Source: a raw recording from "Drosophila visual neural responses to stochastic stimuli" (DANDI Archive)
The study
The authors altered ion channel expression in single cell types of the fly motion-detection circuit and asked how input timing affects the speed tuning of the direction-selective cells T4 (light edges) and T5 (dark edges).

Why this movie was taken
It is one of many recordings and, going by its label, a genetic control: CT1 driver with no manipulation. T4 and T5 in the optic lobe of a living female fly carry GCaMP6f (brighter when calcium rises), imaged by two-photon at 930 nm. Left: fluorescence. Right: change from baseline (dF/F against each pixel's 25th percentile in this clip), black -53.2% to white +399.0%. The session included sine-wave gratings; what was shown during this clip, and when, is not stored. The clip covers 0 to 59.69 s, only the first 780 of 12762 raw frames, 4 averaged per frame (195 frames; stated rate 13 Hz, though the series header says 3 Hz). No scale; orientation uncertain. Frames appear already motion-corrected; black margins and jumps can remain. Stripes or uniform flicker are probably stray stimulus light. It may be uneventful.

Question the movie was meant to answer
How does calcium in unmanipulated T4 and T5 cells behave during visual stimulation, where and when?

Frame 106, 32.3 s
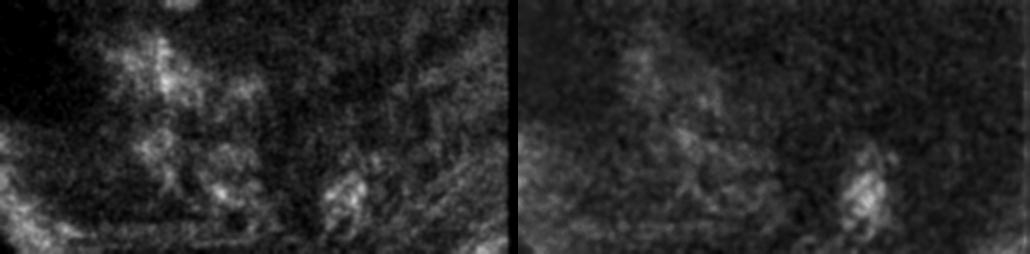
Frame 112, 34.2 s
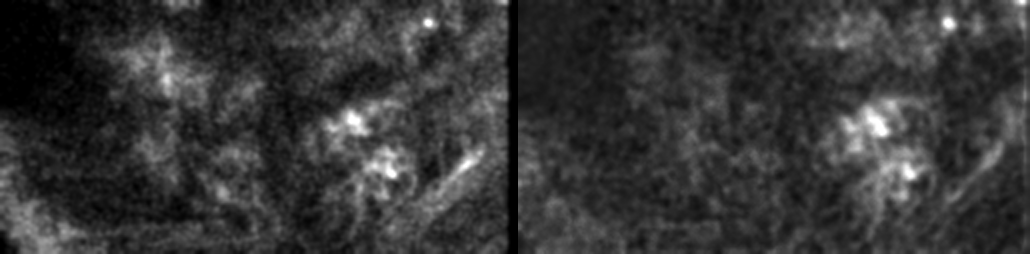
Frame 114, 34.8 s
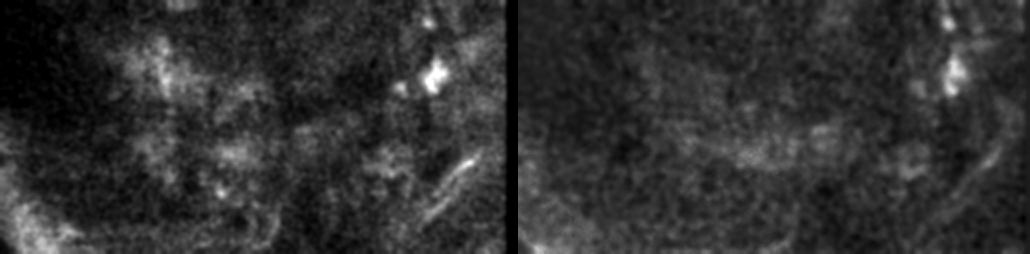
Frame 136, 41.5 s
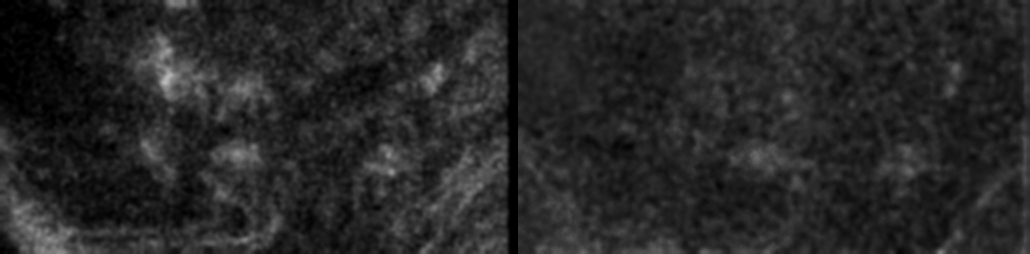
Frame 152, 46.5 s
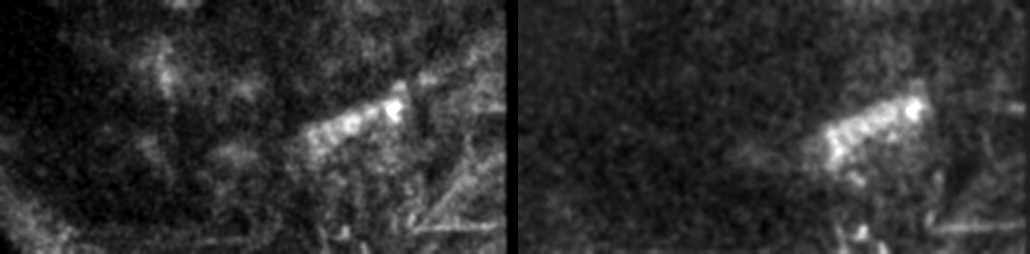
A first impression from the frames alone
Long-lasting clusters go dark as the opposing wave starts in the deeper row, twice. Seen: a cluster beside the fibres stays bright from about 28.6 to 33.8 s and is replaced by fine branches by 34.2 s, when the deeper-row wave is strong. A different compact group builds from 43.1 to 45.8 s and is gone by 46.5 s, when the segmented band of the next deeper-row wave is strong. In both cases a seconds-long elevation is lost in a few tenths of a second. Known: T4 and T5 receive inhibition that opposes null-direction motion, and calcium imaging usually shows this poorly because resting calcium is already low. Inference: tonic activity between edges could reveal suppression of cells tuned to the other direction as an edge passes. The fibres sharpen or change texture at both times, so local movement is a serious rival, as is a stimulus simply ending.

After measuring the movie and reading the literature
Long-glowing motion-cell clusters switch off as waves pass
In one living fly, two small clusters of motion-detecting nerve-cell processes that had glowed for seconds went dark within about a third to one second as a wave of activity passed (three of the four abrupt losses counted), but the minute of film cannot show whether they were inhibited by the opposite motion direction or simply lost their drive.

The cause cannot be tested here: stimulus times, edge direction and polarity, a structural channel and the full recording are missing, and one timing test came out against wave-locking. What follows is mainly a description of two clusters in one fly.

T4 and T5 cells signal moving light and dark edges. The first reader saw two clusters that stayed bright for seconds and vanished as a wave lit the neighbouring deeper row, and suggested inhibition by cells tuned to the opposite direction. Both losses are in the pixels (2 of 2). One cluster falls from 679 to 409 units in 0.6 s as the row reaches 827; the other from 936 to 527 as the row reaches 1094. Lateral shifts stayed under 3 displayed pixels; axial movement is untested.

Counting every steep loss in these clusters gives four, three at waves shared with other flies. Two of those four were used to choose the masks; of the other two, one is at a shared wave. Of seven elevated episodes, four end elsewhere. Across all sustained sites, locking to waves passes a shift test in one of five flies, not in this one. A looser comparison, loss across waves against loss within intervals, favours waves in three of four other movies.

Opponent inhibition is neither shown nor excluded. One cluster was lost at 25 s with a weak row signal and switched on at 34 s by a strong one. Sustained losses are not faster than the fading of brief flashes, but a simulation shows that at 3.25 frames per second much faster losses would look nearly the same, so that evidence is weak. Averaging limits timing; it could not create the elevations themselves.

Waves recur within about 1.6 s at the same four times in four of five flies, so an unrecorded common stimulus is likely. My preferred reading, about 50% and inferred, is that such a transition ends or reverses local drive. A stronger version, sites alternating between two tonic states, fits 57 of 104 and 19 of 42 sites in two flies but 11 of 110 in this one, 5 of 49 and 2 of 12 in the others. Opponent inhibition gets 25%, coincidence 15%, tissue motion 10%.

The nearest opened paper, PMC10620086, already shows opponent inhibition of T4/T5 terminals with reduced calcium; PMC8371135 gives sustained Tm9 input but no significant T5 calcium decrease to ON bars, and modelling in PMC6917495 favours direct inhibition over removal of excitation in T5. The source paper could not be read. What remains new is small: seconds-long local elevations that ended abruptly, mostly at waves. The full recording with stimulus times would decide.

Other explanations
1. Motion-opponent inhibition from the opposite-direction layer (about 25%). For: published wiring and null-direction calcium reduction in T4c terminals; loss within about one frame of row onset in 2 of 2 reported cases. Against: B is lost at 25 s with a weak row and turned on at 34 s with a strong one. Decay speed hardly discriminates: sustained losses have median half-times 0.32, 0.36, 0.28, 0.50, 0.42 s against 0.28, 0.24, 0.27, 0.25, 0.28 for brief transients, but in simulation true half-times of 0.02 and 0.14 s read 0.23 and 0.29, so fast truncation would be largely hidden. No consistent undershoot (-1.5 to +0.1 noise SD, a minimum and so biased low), which is weak evidence because resting calcium is near its floor.
2. Coincidence with spontaneous or drifting activity (about 15%). For: 1 of 2 unselected steep losses at a shared wave, 4 of 7 episodes ending elsewhere, field-wide locking not significant. Against: 3 of 4 steep losses coincide with shared waves.
3. Tissue motion (about 10%). For: fibre template correlation falls to 0.48-0.53 and shifts reach 2.9 displayed px. Against: shifts are small beside the clusters, and B lights in the frame in which A is fading. Axial movement is untested.

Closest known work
Nearest: PMC10620086 (opened, passages read). LPi cells give motion-opponent inhibition to T4/T5 axon terminals, and T4c terminals show hyperpolarisation and calcium reduction to null-direction motion. Same: T4/T5 calcium falling with opposing activity. Differs: known directions, genetic tests and trial averages. Left as new here: only a description of seconds-long local elevations lost at a wave, 3 of 4 steep losses in two clusters of one fly.
PMC8371135 (opened, passages read): sustained OFF responses and calcium decreases to ON in Tm9; contrast-opponent T5 fields; but no significant T5 calcium decrease to ON bars. Same: a possible route to tonic drive removed by an opposite edge. Differs: tonic T4/T5 sites are not its subject in the passages read.
PMC6917495 (opened, passages read): T5 whole-cell recordings with persistent offset hyperpolarisation and null-direction suppression; its model with removal of excitation does worse than direct inhibition, which counts somewhat against my reading.
PMC5582866 (abstract only): null-direction suppression in all T4/T5 subtypes.

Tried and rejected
Field-wide locking of sustained offsets to waves: passes in 1 of 5 flies. Two-state switching as a general rule: 2 of 5 flies, not the main movie. Decay faster than brief transients: not found, but the test resolves poorly below about 0.15 s. Undershoot: none consistent. In-plane motion: too small. Saturation: <0.2%. The 16.9 s onset peak follows the frame-54 jump and is discounted.
Data handling: averaging 4 raw frames blurs the losses and limits timing to 0.31 s, but cannot make a seconds-long elevation or its loss. Pixels came from the left panel, so the dF/F baseline did not create them; fixed contrast clips little. Prior motion correction and a single plane could hide axial movement. The one-minute excerpt leaves few events. Masks, thresholds and windows were chosen on the same data.

